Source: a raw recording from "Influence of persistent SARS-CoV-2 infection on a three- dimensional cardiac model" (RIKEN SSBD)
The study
The authors make 3D sheets of cardiomyocytes, vascular endothelial cells and mural cells from human iPS cells (line 201B6), kept in rocking culture. Persistently infected and mock tissues are filmed before and after 18 h of hypoxia (<0.1% oxygen) plus 48 h in normal oxygen, a model of ischaemia-reperfusion.

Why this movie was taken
It is the infected, before-hypoxia recording, one of four (one per condition), used to assess beat rate and contractile motion. Days since infection, and whether before and after show the same tissue or field, are not recorded. Left: living tissue, apparently transmitted light, unlabelled, fixed contrast. Right: computed motion map of the same field, the absolute fractional brightness difference from a running 6 s median (lightly smoothed; black 0, white 15% or more). It marks displaced texture, not calcium, voltage or force, and depends on local contrast. 400 frames, 0.15 s apart, 0 to 59.85 s, taken by nearest timestamp from a compressed source of about 25 frames per second and shrunk 3-fold. Wholly black frames at 45.90 and 58.35 s are recording gaps. Scale unknown; no pacing or stimulus is recorded. No structures are labelled.

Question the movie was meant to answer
Does the infected tissue move before hypoxia-reperfusion and, if so, where, how strongly and with what timing?

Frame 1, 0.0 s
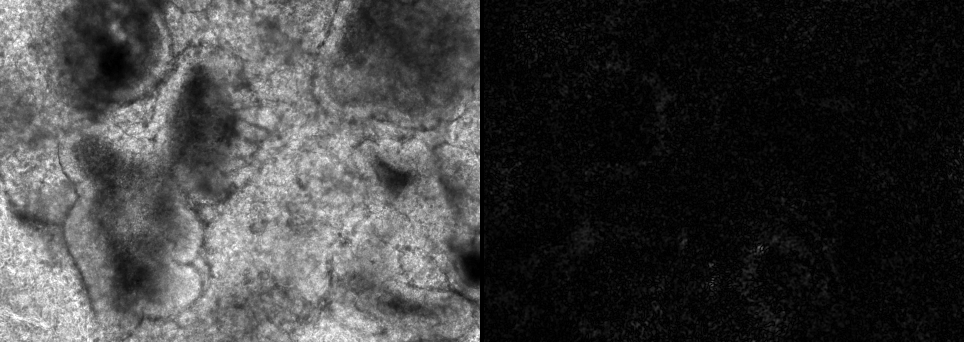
This cardiac tissue combines iPS-derived cardiomyocytes, which generate force, with endothelial and mural cells that give it vascular and supporting components. In cardiomyocytes generally, an action potential admits calcium through L-type channels, ryanodine receptors release more from the sarcoplasmic reticulum, and myosin pulls on actin until SERCA and the sodium-calcium exchanger clear the calcium. Gap junctions pass excitation between cells, and immature iPS-derived cardiomyocytes often pace themselves, so an unpaced sheet can beat. Persistent SARS-CoV-2 infection could disturb any of these steps; this recording asks what motion the infected tissue retains before hypoxia, though it needs the mock recording to show an effect of the virus.

The tissue is uneven: dense, light-blocking masses, some with rounded, sharply outlined borders, sit among a thinner, translucent sheet. The masses are probably thicker cell aggregates, but without labels neither cell type nor infected cells can be identified. At this moment the tissue lies close to its usual posture, with the motion map almost empty, as expected between beats. Weak patches beside a dense mass and in the thinner sheet may be slight residual displacement or noise. One quiet instant cannot distinguish diastole from a tissue that does not beat.

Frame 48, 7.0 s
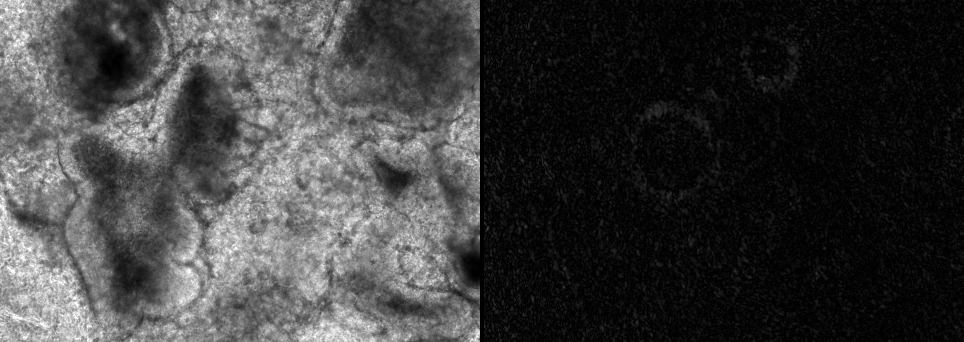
The tissue is at rest after finishing an earlier relaxation, and shows no contraction at the sampled moments: the dense masses, their borders and the thinner sheet keep their positions. Two small spots of displacement in the thinner sheet beside the forked mass, present at 0.0 s, stay in place and fade by about 1.5 s, while that sheet creeps back by a small, shrinking amount. Fixed spots that fade are anchored tissue settling, so the tissue probably beat shortly before the recording began.

What moves through the rest of the interval is probably in the medium. From about 1.7 s a faint ring enters over the large dense mass and glides at nearly constant speed and similar size across the thinner sheet toward the elongated mass, and a smaller ring follows a parallel path. A contraction would pull anchored texture inward and then release it. These rings instead cross different tissue regions without deforming them, as out-of-focus floating cells or debris carried by flow would. Other rings, also passing at 0.0 s, account for part of the weak signal there.

The quiet could reflect a long diastolic interval, failure to fire, or excitation without visible shortening; the map cannot separate these.

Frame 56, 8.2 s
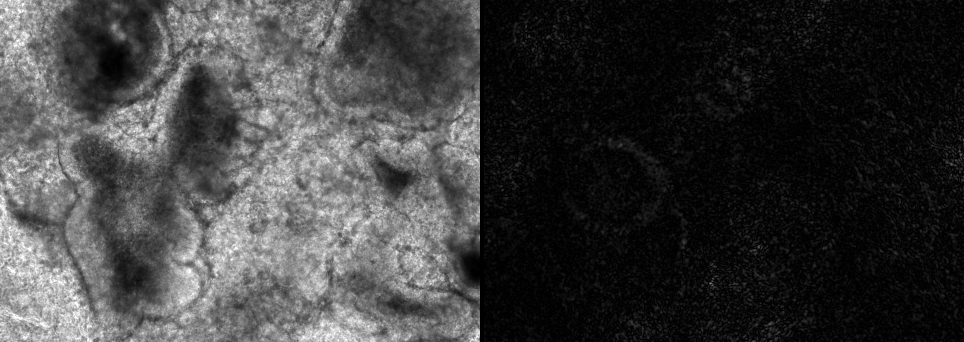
The infected tissue contracts and relaxes here, so it can still fire, release calcium and shorten before hypoxia. No pacing is recorded, so the trigger is probably spontaneous. Displacement appears at 7.2 s, mainly in the thinner sheet beside the forked dense mass, with a weaker patch near the opposite edge of the field. It involves nearly the whole field by 7.5-7.6 s, fades by 7.8 s and is almost gone by 8.2 s, as expected when calcium is cleared and the stretched tissue recoils.

The region that moves first also fades early, while the sheet on the far side, near the small dark masses, stays displaced longest. Sequential activation could explain this, but so could local differences in contraction or passive pulling by neighbours. Weak signal inside the masses may reflect poor contrast.

The rings reappear farther along their paths after the beat, supporting drift in the medium. The preceding quiet now looks more like a long diastolic interval than arrest.

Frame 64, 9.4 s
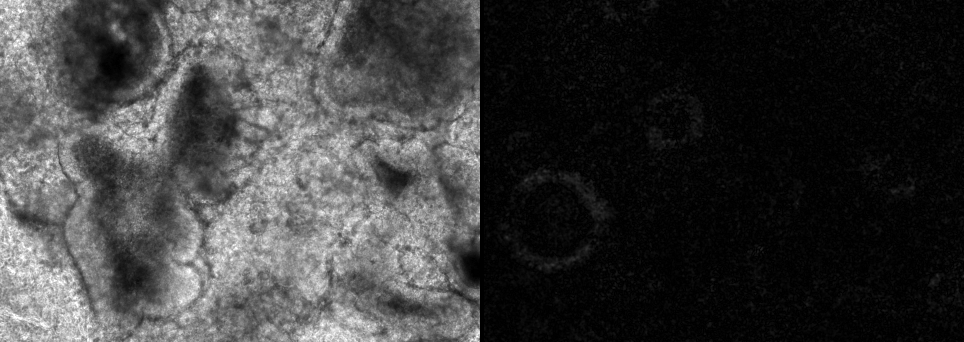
The infected tissue finishes relaxing and enters diastole, with no second beat by 9.4 s. Relaxation has a slow tail: most of the displacement is recovered by about 8.1 s, but at 8.2 s a weak residue is still scattered over the thinner sheet. It fades over the next second and stands out longest, until about 9.2 s, in two small fixed patches of the sheet beside the forked mass. This tail is probably slow viscoelastic settling of cells and matrix, or the last calcium being cleared while a few cross-bridges detach. The map cannot separate these, and it does not link the tail to the virus without the mock recording. The sheet and masses return close to their pre-beat posture, so the beat left no obvious lasting deformation.

The two rings keep drifting on parallel paths while the tissue rests, the larger crossing the forked mass without moving its borders. A fainter ring appears near the small dark mass and drifts as well. This strengthens the case for material in the medium.

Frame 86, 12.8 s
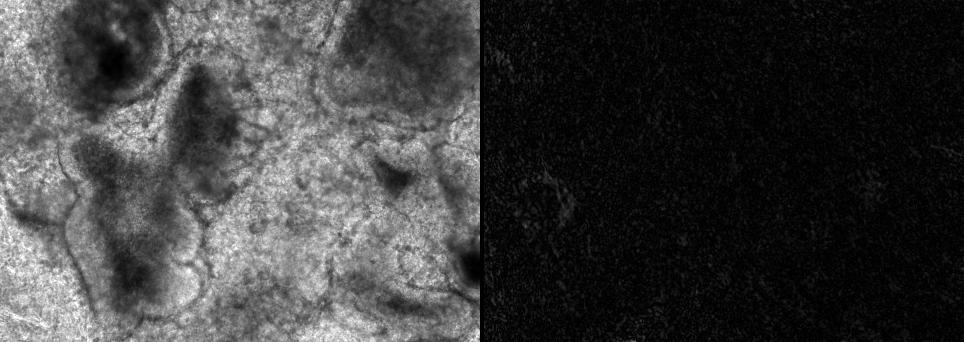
The infected tissue stays in diastole, with no second contraction through 12.2 s: sheet and masses hold their positions. A beat like the last, with its relaxation tail, would probably not fit between samples about 0.6 s apart, so onset-to-onset spacing already exceeds 5 s, or fewer than about 12 beats per minute for this cycle. In other iPS-derived cardiomyocytes, pacing depends on slow diastolic depolarization through HCN and sodium-calcium exchange currents. Weak pacemaker drive could explain the long pause, but so could excitation without visible shortening.

At 12.8 s faint, fine-grained signal spreads across much of the field and is brighter in a small patch of sheet beside the forked mass's base, at the field's edge. This is probably the start of another contraction, with the wider signal a slight pull on the whole tissue.

The larger ring leaves the field and others follow similar headings, supporting flow in the medium. The faint ring near the small dark mass also drifts away from it.

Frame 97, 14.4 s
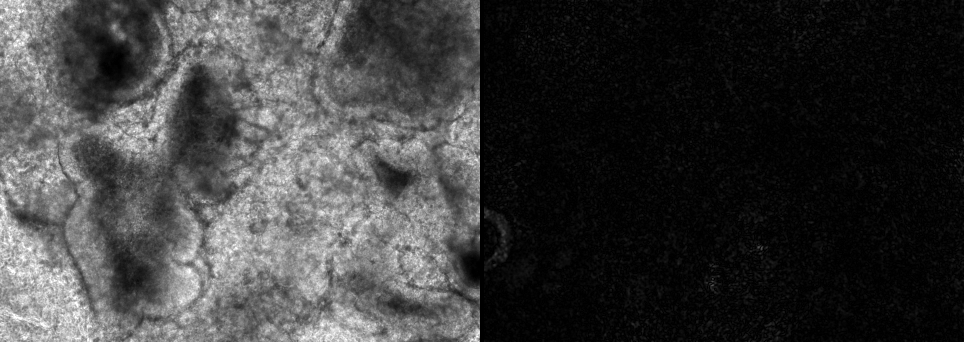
The infected tissue contracts a second time, so it beats repeatedly, apparently on its own. Onsets near 7.1 and 12.8 s lie about 5.7 s apart, or between 10 and 11 beats per minute for this one interval.

The order of motion also repeats. At 13.0 s the thinner sheet beside the forked mass and the opposite edge region are already displaced, while the sheet around the small dark mass is nearly still. That far sheet joins by 13.3 s and stays strongly displaced at 13.5 s as the early region fades. The two regions also deform differently: the sheet at the forked mass's base draws together, losing about 3% of its area in the plane, whereas the sheet around the small dark mass slides almost as a block and is slightly stretched. Visible net shortening is therefore local, and much of the late motion may be pulling by neighbours, including tissue outside the field, although a stable activation route through coupled cardiomyocytes could still set the order.

Most recoil is over by 13.8 s. Two small patches in the early-moving sheet fade in place through 14.4 s, which favours slow tissue settling over drifting particles there. The faint signal at 12.8 s was the contraction's onset.

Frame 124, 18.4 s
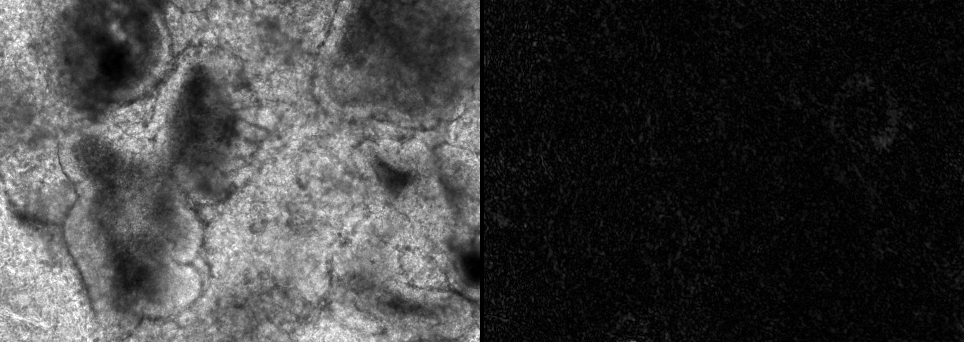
The infected tissue rests in a second long diastole: sheet and masses hold their positions, and no full contraction appears up to 18.4 s, about 5.6 s after the last onset. The slow relaxation tail is essentially over by 15.0 s, when a faint ring of passing material drifts over the same sheet.

At 18.4 s faint, fine-grained signal again spreads widely, strongest in the thin sheet beyond the forked mass, near the field's edge. A similar signal opened the second beat, and a repeat of the 5.7 s interval would put the next onset near 18.5 s. The field shifts very slightly and as one, toward the forked mass's side. This is probably the first slight pull, perhaps transmitted from cells contracting outside the field on that side, though a small movement of the whole tissue for another reason remains possible. It does not show the pacemaker's location.

Another large ring enters over the large dense mass and crosses it without moving its border, which again fits drift in the medium.

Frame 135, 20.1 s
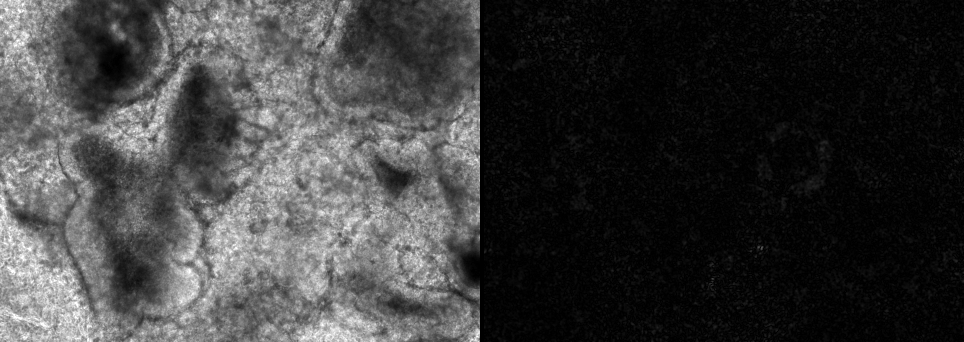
The infected tissue contracts a third time and is back in diastole by about 19.5 s. Onset falls between 18.4 and 18.8 s, about 5.4 to 5.8 s after the second, so the two measured intervals are similar, at roughly 10 to 11 beats per minute. This slow, fairly regular rhythm fits one dominant pacemaker site, possibly outside the field.

The regional order holds again. At 18.8 s the sheet beside the forked mass and the opposite edge region are strongly displaced, with a quieter band between them, perhaps where opposing pulls balance. The sheet around the small dark mass joins by 19.1 s and remains the most displaced at 19.2 s. The faint 18.4 s signal, again just before a beat, is now more likely the first pull.

Two small patches in the early-moving sheet linger in place to 20.1 s while a ring drifts separately, which again points to slow tissue settling there.

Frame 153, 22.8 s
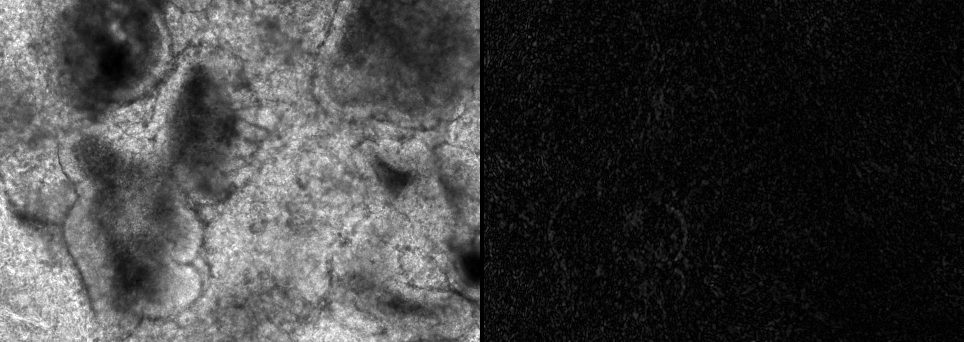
The infected tissue spends most of this interval in its third long diastole: masses and sheet hold their positions, and no full contraction appears at the sampled moments. The small settling patches have faded by about 20.6 s, so mechanical relaxation is essentially complete well before the next beat is due.

At 22.8 s weak, fine-grained signal spreads over much of the field, strongest in the sheet beyond the forked mass, and faintly traces that mass's outer border. Displaced anchored texture would do this, so a slight tissue pull is likelier than noise alone. If this is another beat starting, the interval would be only about 4.0-4.4 s, shorter than the previous two, perhaps from earlier firing by the pacemaker or a second site. A slight whole-field shift remains possible, and one sample cannot decide.

A ring keeps drifting from the open sheet toward the forked mass during the quiet, so the arc near the mass's inner border may be this passing material rather than tissue motion.

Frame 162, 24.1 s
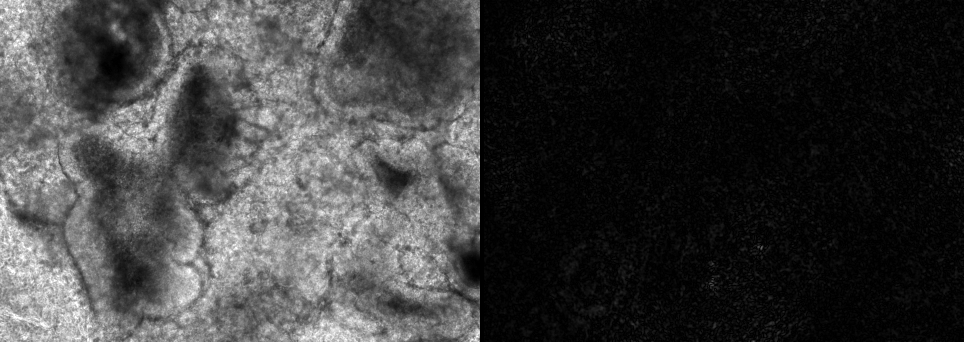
The infected tissue contracts a fourth time, confirming the weak signal at 22.8 s as the start of a beat. Onset follows the third by about 4.0 to 4.7 s, or roughly 13 to 15 beats per minute for this cycle, so the slow rhythm is less regular than the first two intervals suggested.

The regional order holds despite the earlier firing. At 23.1 s the sheet beside the forked mass and the opposite edge region lead, with a quieter band between them; the sheet around the small dark mass joins by 23.2 s and is still strongly displaced at 23.4 s. The same order suggests that the usual pacemaker fired sooner, although a second site feeding the same route remains possible.

Most recoil is over by 23.7 s, and two small settling patches linger in the early-moving sheet through 24.1 s. A ring is on the forked mass again at 24.1 s, farther along its path than before the beat, as passing material would be.

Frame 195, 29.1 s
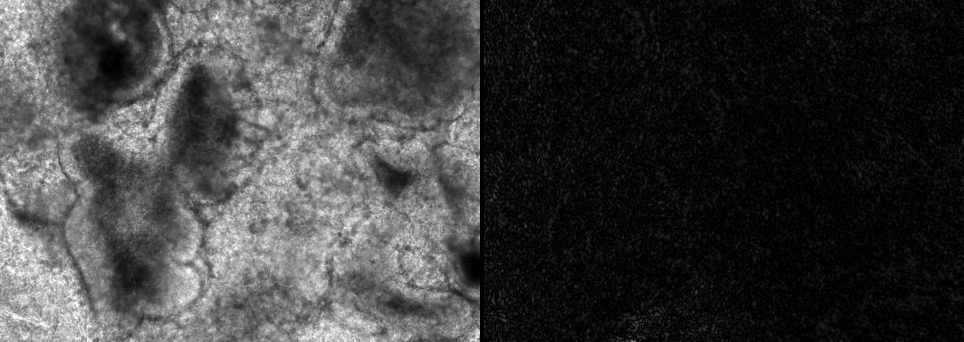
The infected tissue rests in its fourth long diastole. Sheet and masses hold their positions, the settling patches are nearly gone by 24.9 s and absent by 25.8 s, and no full contraction appears. The samples are about 0.8 s apart, but a beat between them would probably have left a settling tail, so the early fourth beat does not seem to have begun a faster rhythm.

At 29.1 s fine-grained signal appears across the field, strongest beyond the forked mass, and faintly traces that mass's outer border. Similar signal came before the last three beats, so this is probably the first pull of a fifth, perhaps transmitted from outside the field. If so, the interval returns to roughly 5-6.5 s; a whole-field shift remains possible. A small brighter patch beside the mass's base could be local contraction or passing material.

The ring over the forked mass drifts out of the field by about 26.7 s without moving its borders, as passing material would.

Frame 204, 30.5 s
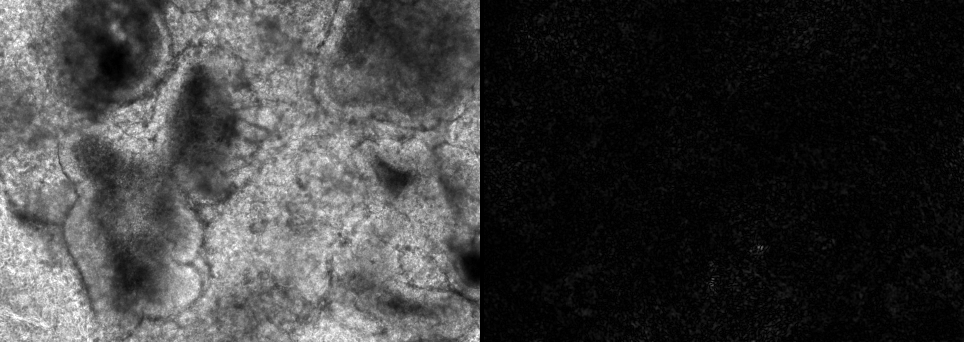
The infected tissue contracts a fifth time, so the faint pull at 29.1 s was the start of a beat. Matching first pulls at 22.8 and 29.1 s puts this interval near 6.3 s, the longest between recorded beats so far, right after the shortest. The mean over four intervals remains about 5.5 s, or 11 beats per minute. Spontaneous variation in one pacemaker could give this short-long pair, as could an early beat from a second site that reset it.

By 29.4 s almost the whole sheet is displaced, most strongly beyond the forked mass. That motion fades by 29.7 s, while the sheet around the small dark mass stays displaced longer, so the late part of the regional sequence persists. The bright patch beside the forked mass's base at 29.1 s becomes one of the strongest areas, which favours early local tissue motion over passing material.

Most recoil is over by 30.0 s. Two small patches remain in place through 30.5 s, as after earlier beats. The sheet around them keeps a similar small fraction of its displacement, so they mark a slow tail that is wider than the patches rather than two slow spots.

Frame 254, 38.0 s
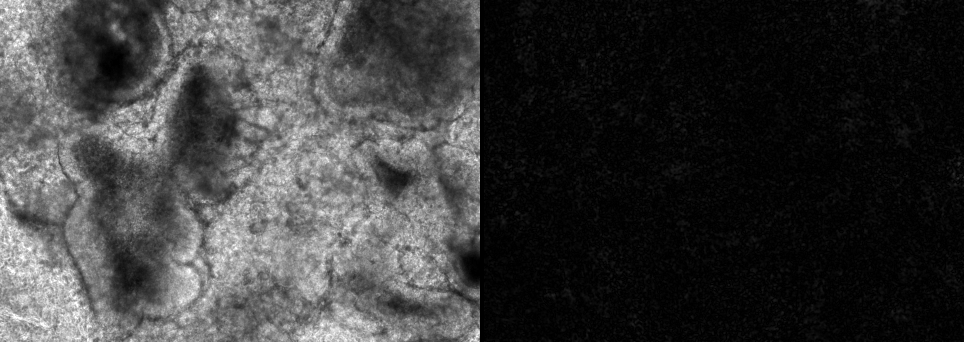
The infected tissue stays in diastole for the longest stretch since its first recorded beat: masses and sheet hold their positions, and no full contraction appears through 38.0 s, about 8.9 s after the last first pull. The samples are about 1.2 s apart, but the two settling patches are still faintly in place at 31.7 s, over 2 s into the cycle. A similar beat between samples should have left such a trace, and none appears from 33.0 s on. The mean interval of about 5.5 s therefore does not describe a stable rhythm.

The pacemaker may have slowed, or it may have fired without exciting this region. A single dropped beat would put the next near 40-41 s. Without mock or electrical recordings, the pause cannot be tied to infection.

At 38.0 s faint, diffuse signal reappears, weaker than the earlier pre-beat pulls, so it may be a first pull or just noise. Rings at 31.7 and 34.2 s leave the tissue undeformed, as drifting material would.

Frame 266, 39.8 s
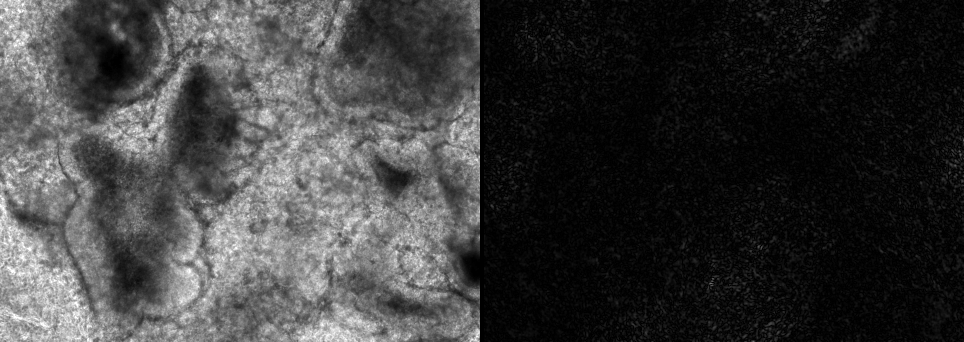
The infected tissue contracts a sixth time and is almost fully relaxed by 39.8 s, so the long pause was not arrest. Onset falls between 38.6 and 38.9 s, roughly 9.5 s after the fifth, the longest interval so far. The contraction is as large as the earlier ones, so the longer rest did not visibly strengthen it. The faint signal at 38.0 s was probably the start of the pre-beat tug: from then to 38.6 s the whole field shifts slightly and together toward the forked mass's side, perhaps pulled by tissue outside the field.

The beat comes sooner than the 40-41 s I estimated for a single dropped beat, which slightly favours a slowed pacemaker. Because intervals between recorded beats have ranged from about 4 to 6.3 s, a firing that failed to excite this region remains possible.

The regional order survives the pause: at 38.9 s the sheet beside the forked mass and the opposite edge region lead, while the sheet around the small dark mass is nearly still; it joins by 39.1 s and is the most displaced at 39.5 s. Timing therefore varies while the route, or the mechanical pattern, stays stable. Faint settling signal again lingers in the early-moving sheet.

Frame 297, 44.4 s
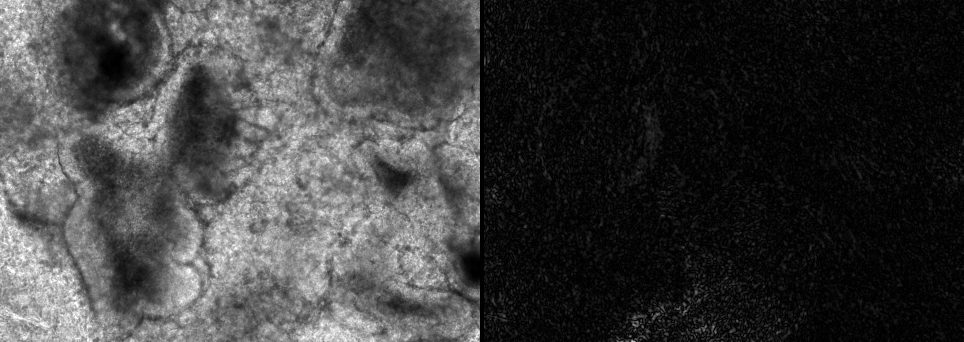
The infected tissue finishes relaxing after its sixth beat, rests, and is probably starting a seventh at 44.4 s. The two settling patches fade in place and are nearly gone by 41.2 s, the same slow tail as after earlier beats. The masses and sheet then hold their positions through 43.6 s.

At 44.4 s fine-grained signal appears in the early-moving sheet, strongest beside the forked mass's base at the field's edge, and weakens away from it. Earlier first pulls were also strongest on this side, so contraction probably begins here or is pulled from just outside the field; mechanical motion cannot show where excitation began. If confirmed, onset follows the sixth by about 4.7-5.8 s, back within the usual range, so the 9.5 s pause did not begin a lasting slowing. The tissue also rested for about 7 s, after settling from an unseen beat, before its first recorded contraction, so occasional long cycles may belong to this rhythm.

A large ring drifts steadily onto the forked mass without displacing its borders, so the arc there is probably passing material, not contraction.

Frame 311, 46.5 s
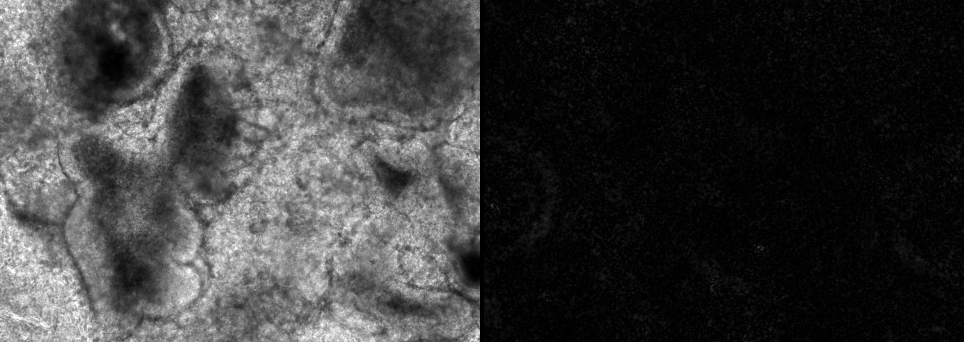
The infected tissue contracts a seventh time and is almost fully relaxed by 45.5 s, so the weak pull at 44.4 s was the start of a beat. Onset follows the sixth by roughly 5.5-5.8 s, close to the first two intervals, so whatever caused the long pause did not slow the next cycle. The mean over six intervals is now about 6.2 s, or 10 beats per minute, but individual intervals vary more than twofold.

The regional sequence holds. At 44.7 s the sheet beside the forked mass and the opposite edge region are strongly displaced; by 45.1 s both have weakened, and the sheet around the small dark mass moves most. Activation through coupled cardiomyocytes, or fixed differences in mechanics, could still explain this order.

The two settling patches reappear in place, one lasting to 46.5 s, where they make the tissue's slow tail of recoil easiest to see. The ring's arc keeps drifting across the forked mass after the beat, confirming passing material there.

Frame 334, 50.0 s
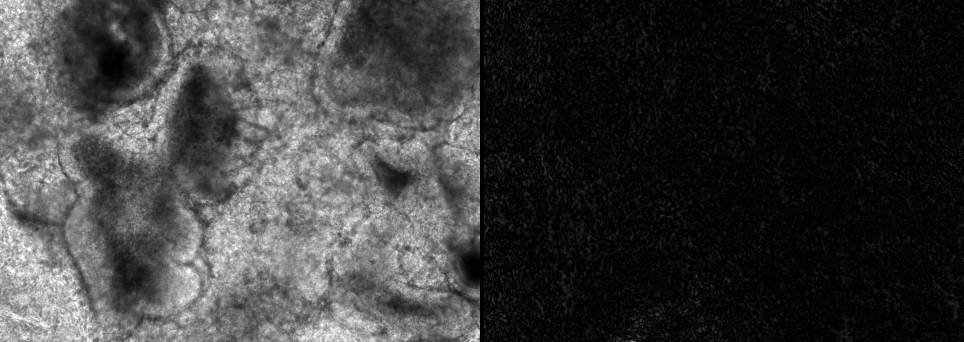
The infected tissue completes its recovery from the seventh beat, rests, and is probably starting an eighth at 50.0 s. The last settling patch is gone by 47.1 s. Sheet and masses then hold their positions through 49.4 s, with no sign of an extra beat, although the samples are about 0.6 s apart.

At 50.0 s fine-grained signal spreads over much of the field, strongest on the forked mass's side. It faintly traces that mass's outer border and brightens in the sheet beside its base, where the earlier first pulls at 29.1 and 44.4 s were also strong. Shortening there, or a pull from just outside the field, is likelier than noise, though a slight whole-tissue shift remains possible. If confirmed, the interval is near 5.6 s, matching the previous cycle and suggesting that pacing has steadied since the long pause.

The ring leaves the forked mass and reaches the field edge by 47.7 s without displacing the tissue, as drifting material would.

